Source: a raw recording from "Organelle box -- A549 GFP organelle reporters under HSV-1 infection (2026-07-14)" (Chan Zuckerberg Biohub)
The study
Live A549 human lung adenocarcinoma cells, each well carrying one GFP-tagged organelle marker, were left uninfected or infected with mCherry-tagged herpes simplex virus 1 (HSV-1) at MOI 3 and imaged on a spinning-disk confocal.

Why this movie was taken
It is one of 17 uninfected control fields for this marker (wells A6 and B6), to compare with 32 infected fields; it was not chosen for what it shows. This field is in well B6; no virus was added. Top left: GFP-tagged ATP1B3, a plasma membrane marker, as a maximum projection that may not span the cells' whole depth. Top right: label-free phase, one plane. Bottom left: the virus's mCherry channel, one plane. Bottom right: Hoechst (DNA), one plane. Seven frames, at 0, 3, 6, 9, 12, 15 and 18 h after virus was added to the infected wells; cells can move, divide or detach unseen between frames. Scale 0.351 µm per pixel. Fluorescence is shown with gamma 0.7 and fixed contrast, so the brightest parts can saturate. Bleaching, drift and focus are uncorrected. Fields of one well may overlap and are not independent replicates.

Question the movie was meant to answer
Without virus, what do the ATP1B3 signal, cell shape, cell number and nuclei do over 18 h, as a baseline for the infected wells?

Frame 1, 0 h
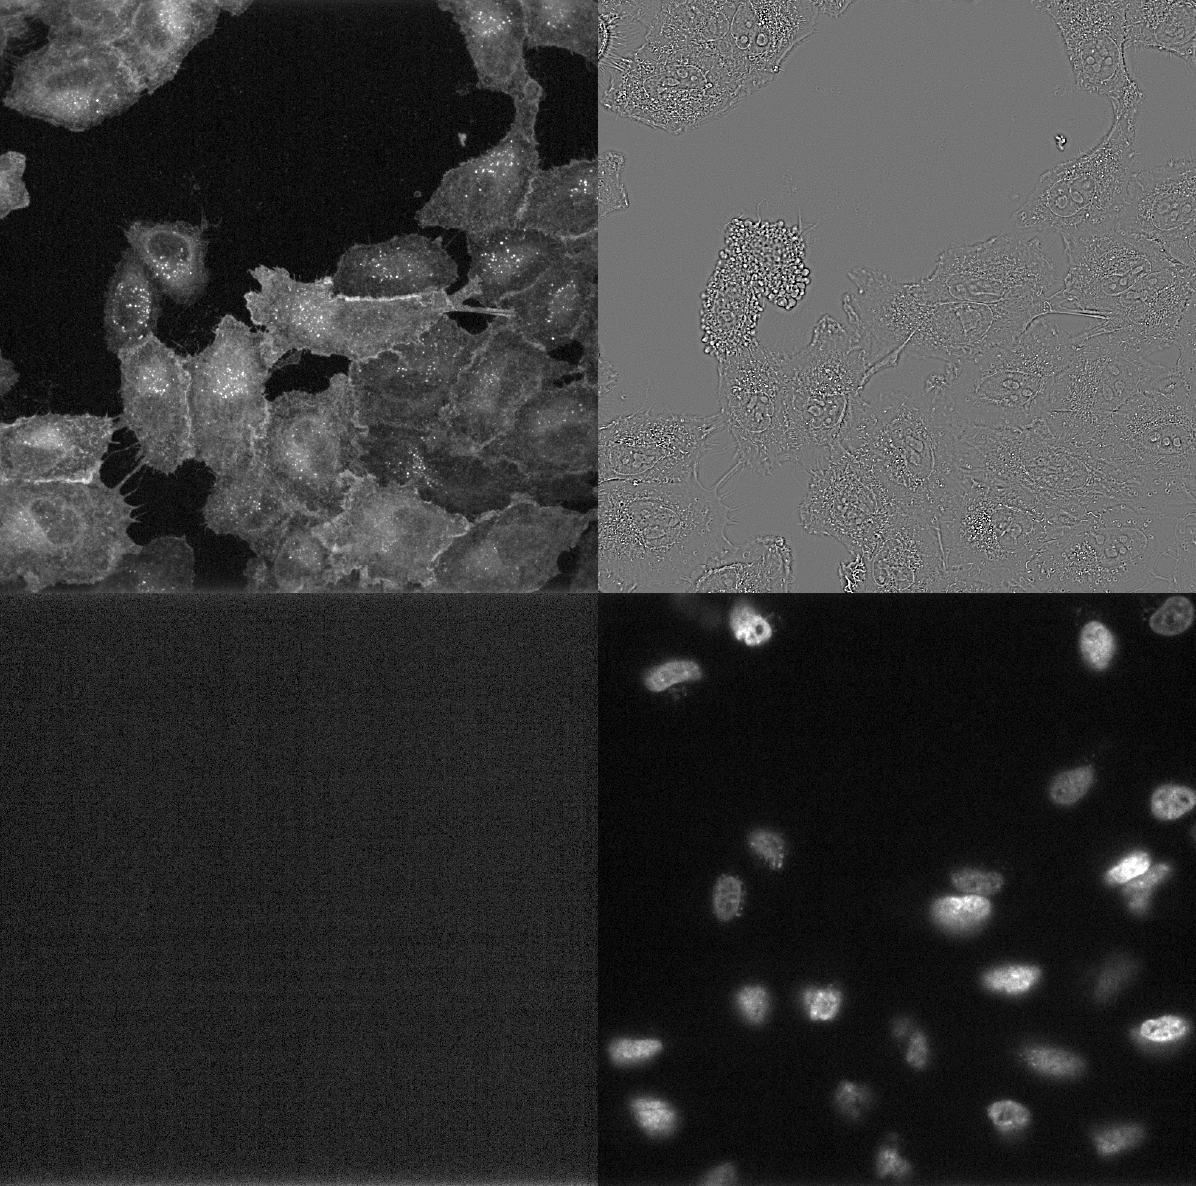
These A549 lung carcinoma cells run on the Na⁺/K⁺-ATPase, whose β subunit, here the GFP-tagged ATP1B3, helps the catalytic α subunit fold, leave the ER and reach the plasma membrane, where the pump maintains the ion gradients that set cell volume and membrane potential. HSV-1 is known to remodel host membranes, round cells up and reorganise nuclei; this virus-free field shows what the cells do without it, and its mCherry channel contains only noise.

At the start the cells are mostly spread and adherent, forming a loose epithelial sheet beside a large opening; about a third of the field is bare. ATP1B3 covers their surfaces and outlines ruffled free edges and thin fibres bridging gaps. It is brightest along some cell–cell borders, where two membranes abut or overlap and the projection adds their signal. Clusters of puncta near many nuclei are probably endosomes, lysosomes or Golgi-derived carriers, though no second marker identifies them.

Nearly thirty Hoechst-stained nuclei are visible, counting those cut by the border. Most are oval, several are notched or lobed, and none is clearly mitotic. Two neighbouring cells at the sheet's edge differ: phase shows them covered to their outlines with refractile beads, either vesicles, droplets or surface blebs, and their surface ATP1B3 looks weak, yet their nuclei remain intact. They may be stressed or only partly attached, so uninfected baseline cells already vary.

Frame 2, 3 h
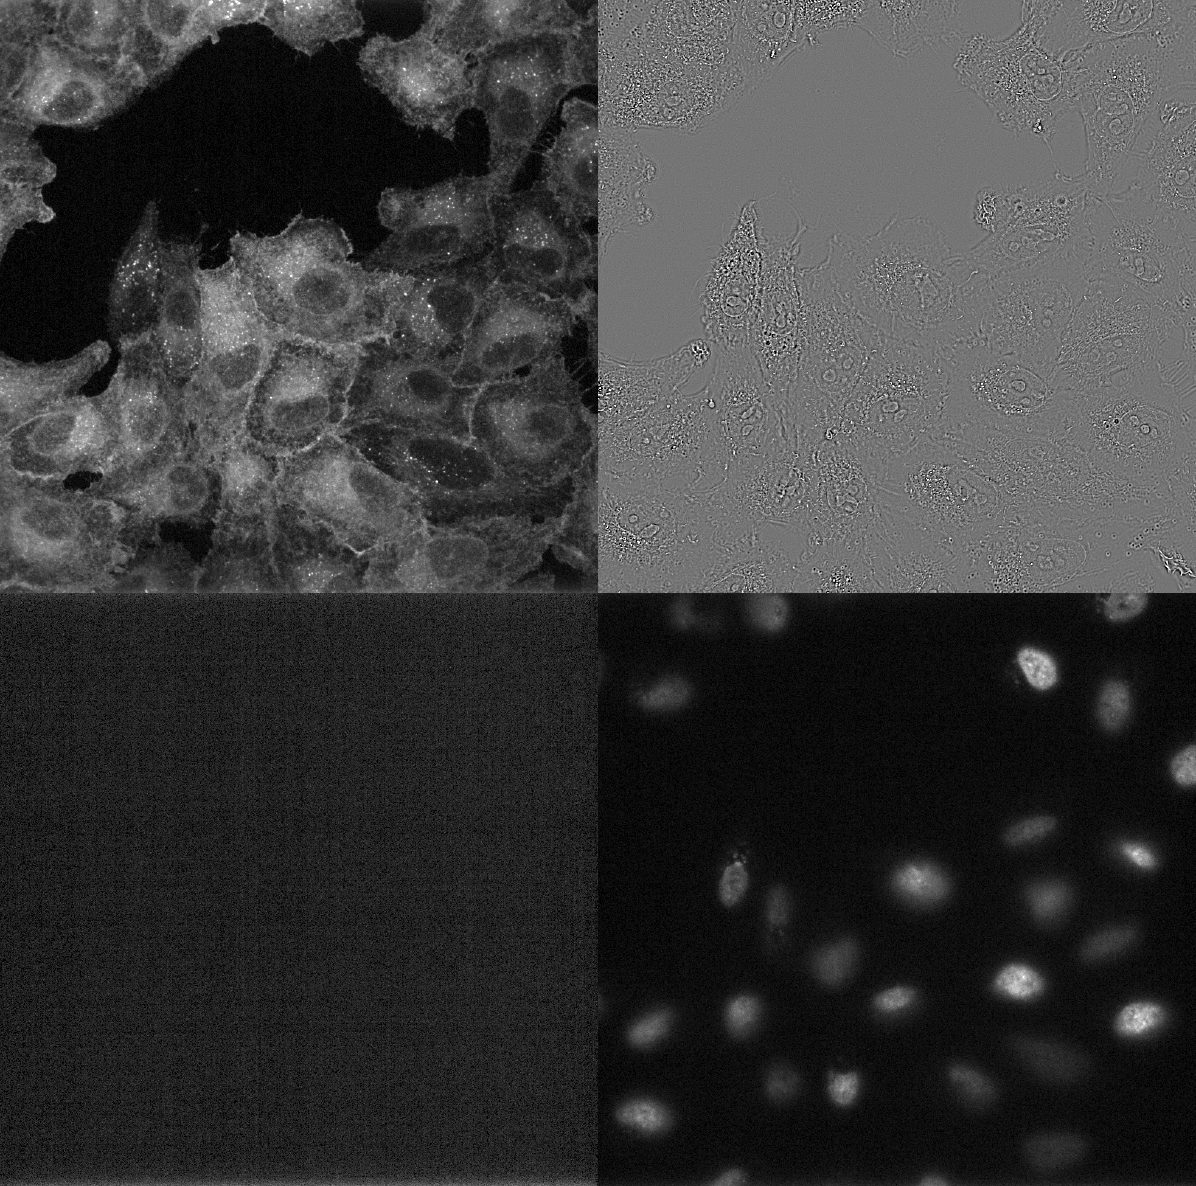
The cells are spreading and crawling into open space, so the sheet becomes more continuous: the bare area shrinks from about a third of the field to less than a quarter. The interior gaps have narrowed or closed, including the one that fibres had bridged, and cells facing the main opening have advanced into it. Actin-driven protrusion and new cell–cell adhesion probably do this, though neither is labelled.

The two bead-covered edge cells, if I match them correctly, have elongated and flattened, with far fewer refractile bodies and intact nuclei. My suspicion of stress now looks less like decline: they were more likely spreading late or recovering.

ATP1B3 still marks borders and ruffled edges, but the brightest puncta have fallen to between a third and a half of their density, while the overall cell signal is only about a tenth lower, and nuclei now appear as dark ovals. Uniform bleaching would not dim the puncta so selectively. Flatter cells or altered trafficking could contribute, and so could a shift in the depth sampled, because many nuclei are also blurred here; lost endosomal cargo therefore cannot be inferred. Visible nuclei remain just under thirty, with no clear mitotic figures, so migration and spreading explain the extra coverage better than proliferation.

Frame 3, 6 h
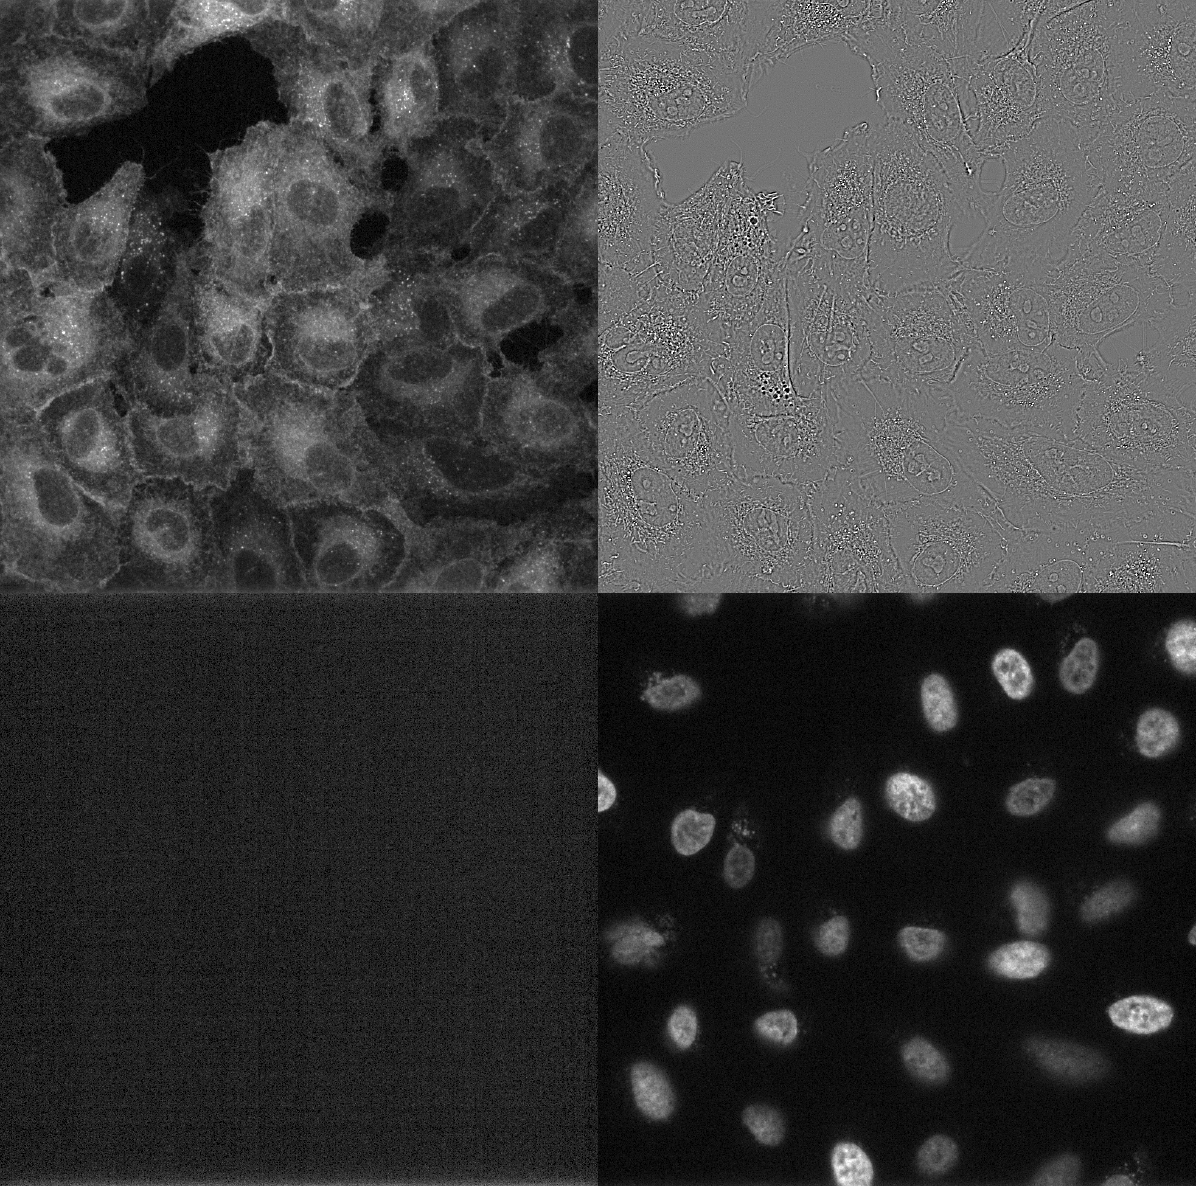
The sheet is closing its free space by collective migration: cells advance from several sides, cutting the bare area from almost a quarter of the field to about 7% and leaving one main opening and a few rounded gaps between neighbours. If I match it correctly, one broad front cell moved its nucleus about 30 µm toward the opening, while several nuclei deeper in the sheet shifted by 5–8 µm, so this is not stage drift. ATP1B3 outlines fine filopodia or retraction fibres on free edges and continuous borders where cells meet.

Visible nuclei have risen from just under thirty to the mid-thirties, through immigration, unseen division or sharper focus; I see no clear mitotic figure. One cell's nuclear area is divided into several lobes, with irregular Hoechst staining, possibly after abnormal division or from indenting vacuoles.

What are probably the two edge cells have stayed flat and are being enclosed by neighbours, but each keeps a compact cluster of large vesicles or droplets beside its nucleus. Hoechst puncta near their nuclei may be dye in lysosomes or cytoplasmic DNA; such irregularities occur here without virus.

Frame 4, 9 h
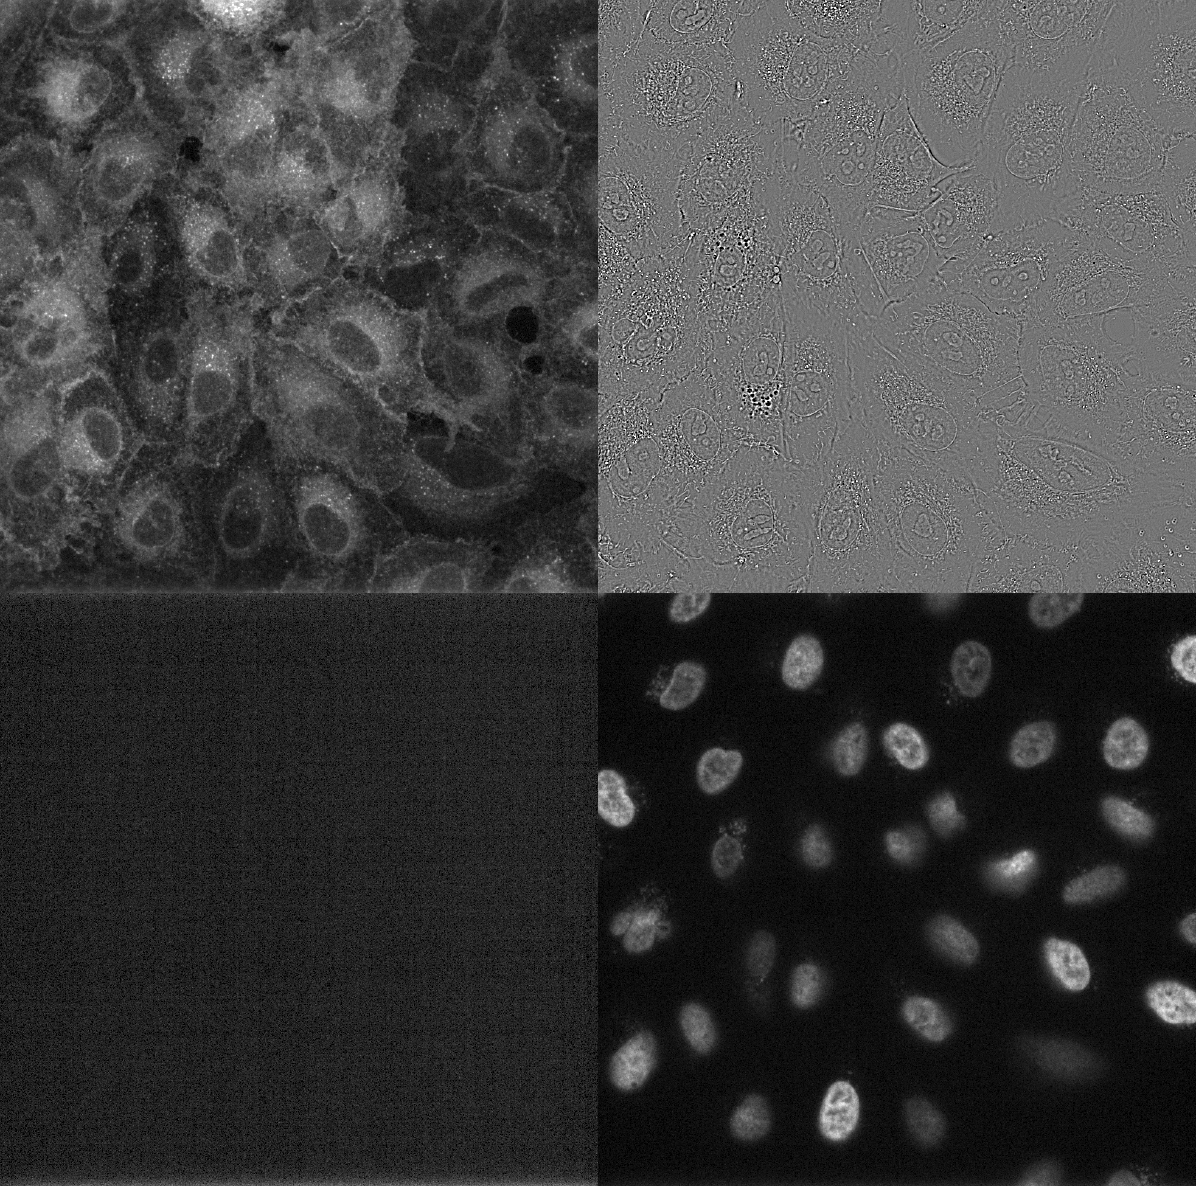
The sheet has now closed its main opening: cells from opposite sides met and covered a gap that was still about 85 µm long at 6 h, and a nucleus lies where there was bare substrate. Only a few small holes remain, less than 1% of the field. Lamellipodial crawling followed by new cell–cell adhesion is the likely mechanism.

Closure did not leave a neat mosaic. Over and beside the former gap, ATP1B3 is bright and uneven with ragged borders, and phase shows sharp ridges between nearby compact cells. Lamellae probably overlap there, so projected membranes add up; that need not mean more pump. Several central nuclei look blurred or angular, consistent with crowding, tilting or sitting at different depths.

Visible nuclei number in the mid to high thirties, with no clear mitotic figure, so immigration and unseen division both remain possible. Two small neighbouring nuclei behind the former gap, each about 155–165 µm² when most are near 200, could be daughters of an unseen division: they lie near where a large, bright, coarsely textured front-cell nucleus sat at 6 h, but crowding leaves the match uncertain. The multilobed nucleus now resolves into distinct lobes without visible collapse, and the vacuole-rich cells persist among neighbours, so neither abnormality has been quickly lethal.

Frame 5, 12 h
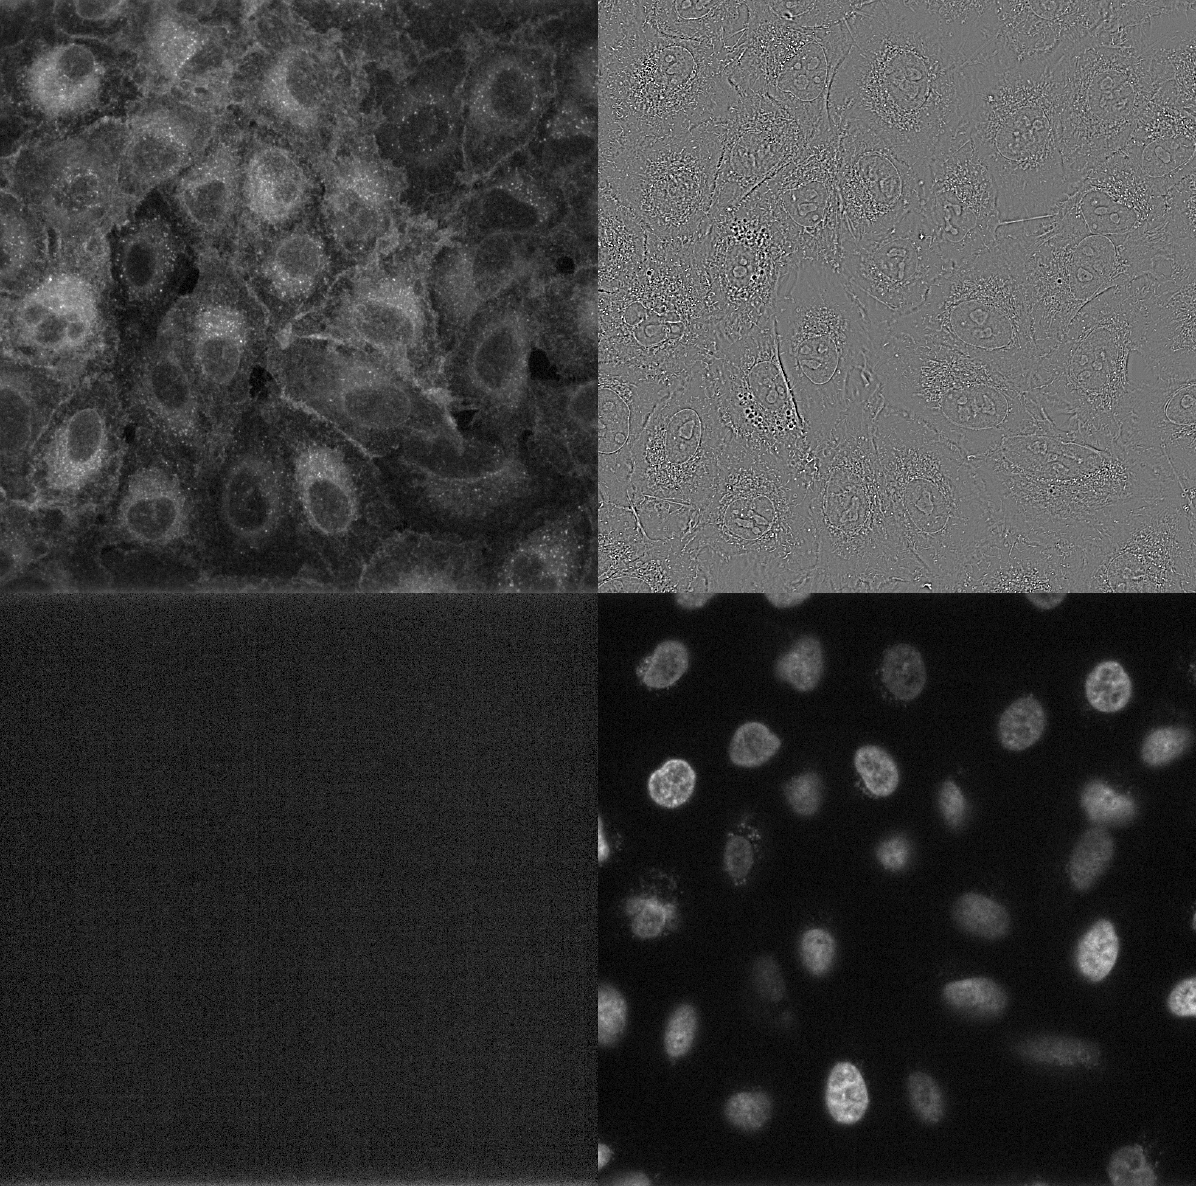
The sheet is shifting from closing its opening to settling: cells are redistributing and flattening within an almost continuous layer. The ragged, uneven ATP1B3 over the crowded upper centre has given way to more separate cells with visible borders and dark nuclear ovals, and the phase ridges there have mostly gone. This supports overlapping lamellae at 9 h, now probably sorted out by spreading, though a change in sampled depth could contribute.

The layer is not sealed. Small ATP1B3-free gaps now lie beside the vacuole-rich cells, while others have changed shape or moved, so cells still pull apart as they crawl. One of these cells keeps its many vesicles and intact nucleus; in the other, the compact vesicle cluster has spread along the cell and its nucleus is fainter, perhaps out of plane. The lobed nucleus persists, with several dark compartments in the ATP1B3 signal.

Visible nuclei stay in the mid-thirties without a clear mitotic figure, so this interval gives no evidence of net growth.

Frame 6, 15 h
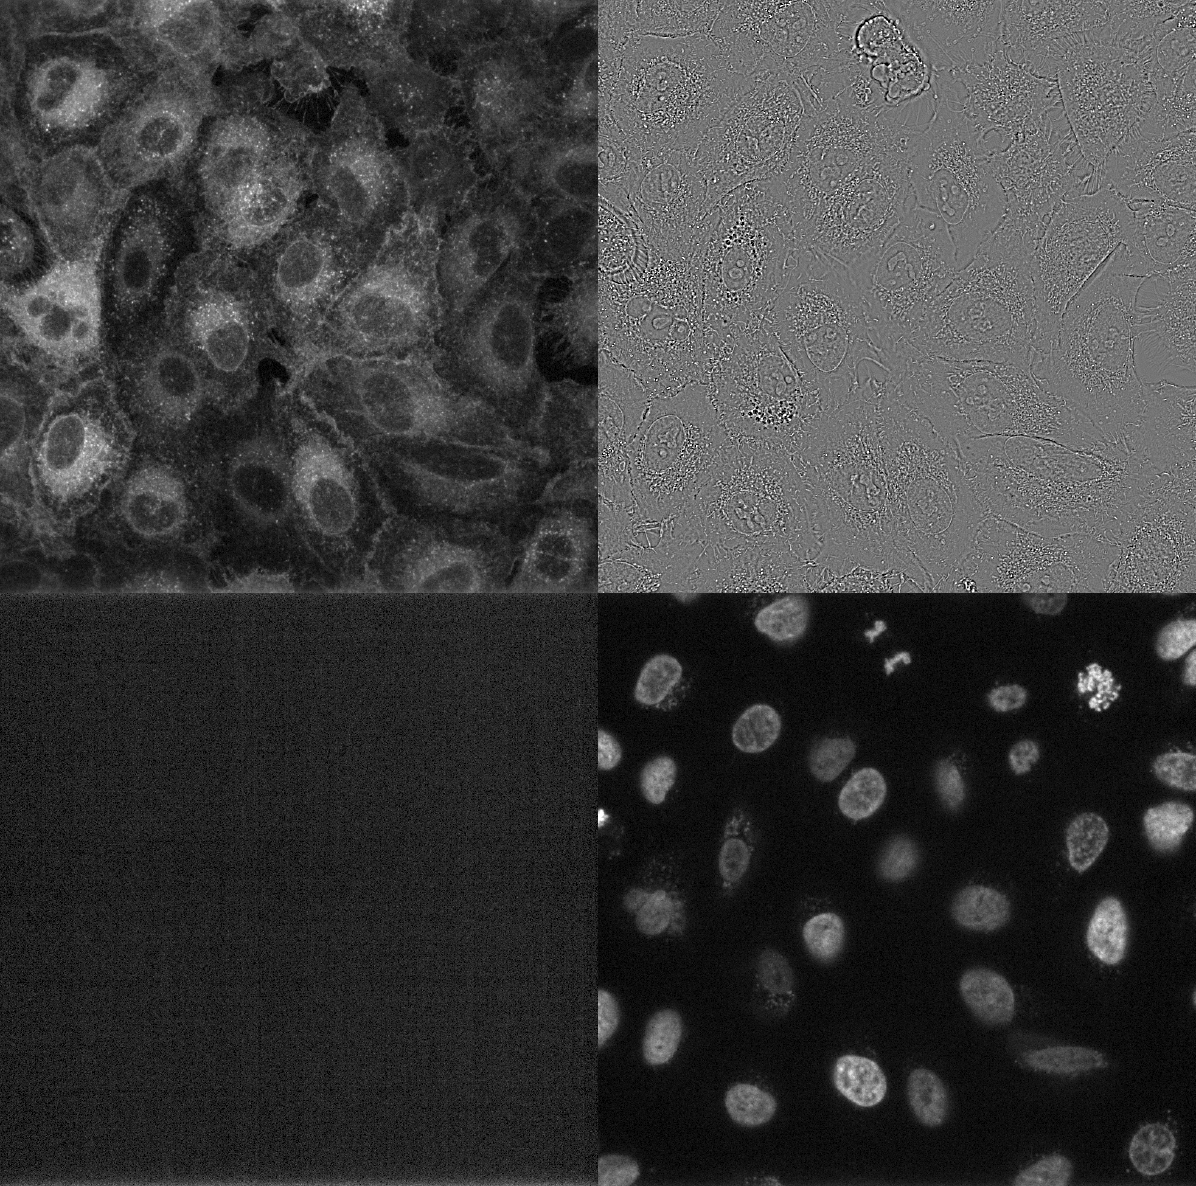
The cells are now clearly dividing. Near the field border, two small masses of condensed chromatin lie about 13 µm apart inside a refractile, pinched and blebbing pair of rounded cell bodies, which fits late anaphase or telophase with cytokinesis under way. ATP1B3 outlines fine fibres reaching from this cell into a neighbouring gap, probably retraction fibres left as it rounded. Nearby, another cell's DNA has condensed into a cluster of distinct chromosomes, and phase shows no nuclear outline or nucleoli; its body is still broad but fringed with fibres, consistent with prometaphase as it begins to retract. A third cell, cut by another border, has rounded inside a fan of fibres and contains condensed DNA. Two nuclei about 21 µm apart, each roughly half the size of the oval nucleus that sat between them at 12 h, are probably its daughters.

Visible nuclei now number nearly forty, so proliferation probably joins migration in filling the layer. Rounded cells with condensed DNA therefore occur without virus and should not be read as infection in the other wells.

Bare area has risen to between 2 and 3% of the field, and several gaps lie around the dividing cells. Mitotic retraction therefore probably opens them: elsewhere, dismantling focal adhesions is what lets cells round and leave retraction fibres (PMC9106588). A larger, fibre-lined gap at another border has no visible mitotic figure, so ordinary crawling may open gaps too. Both vacuole-rich cells and the lobed nucleus persist; the nucleus that faded at 12 h is clearer, supporting a focus effect.

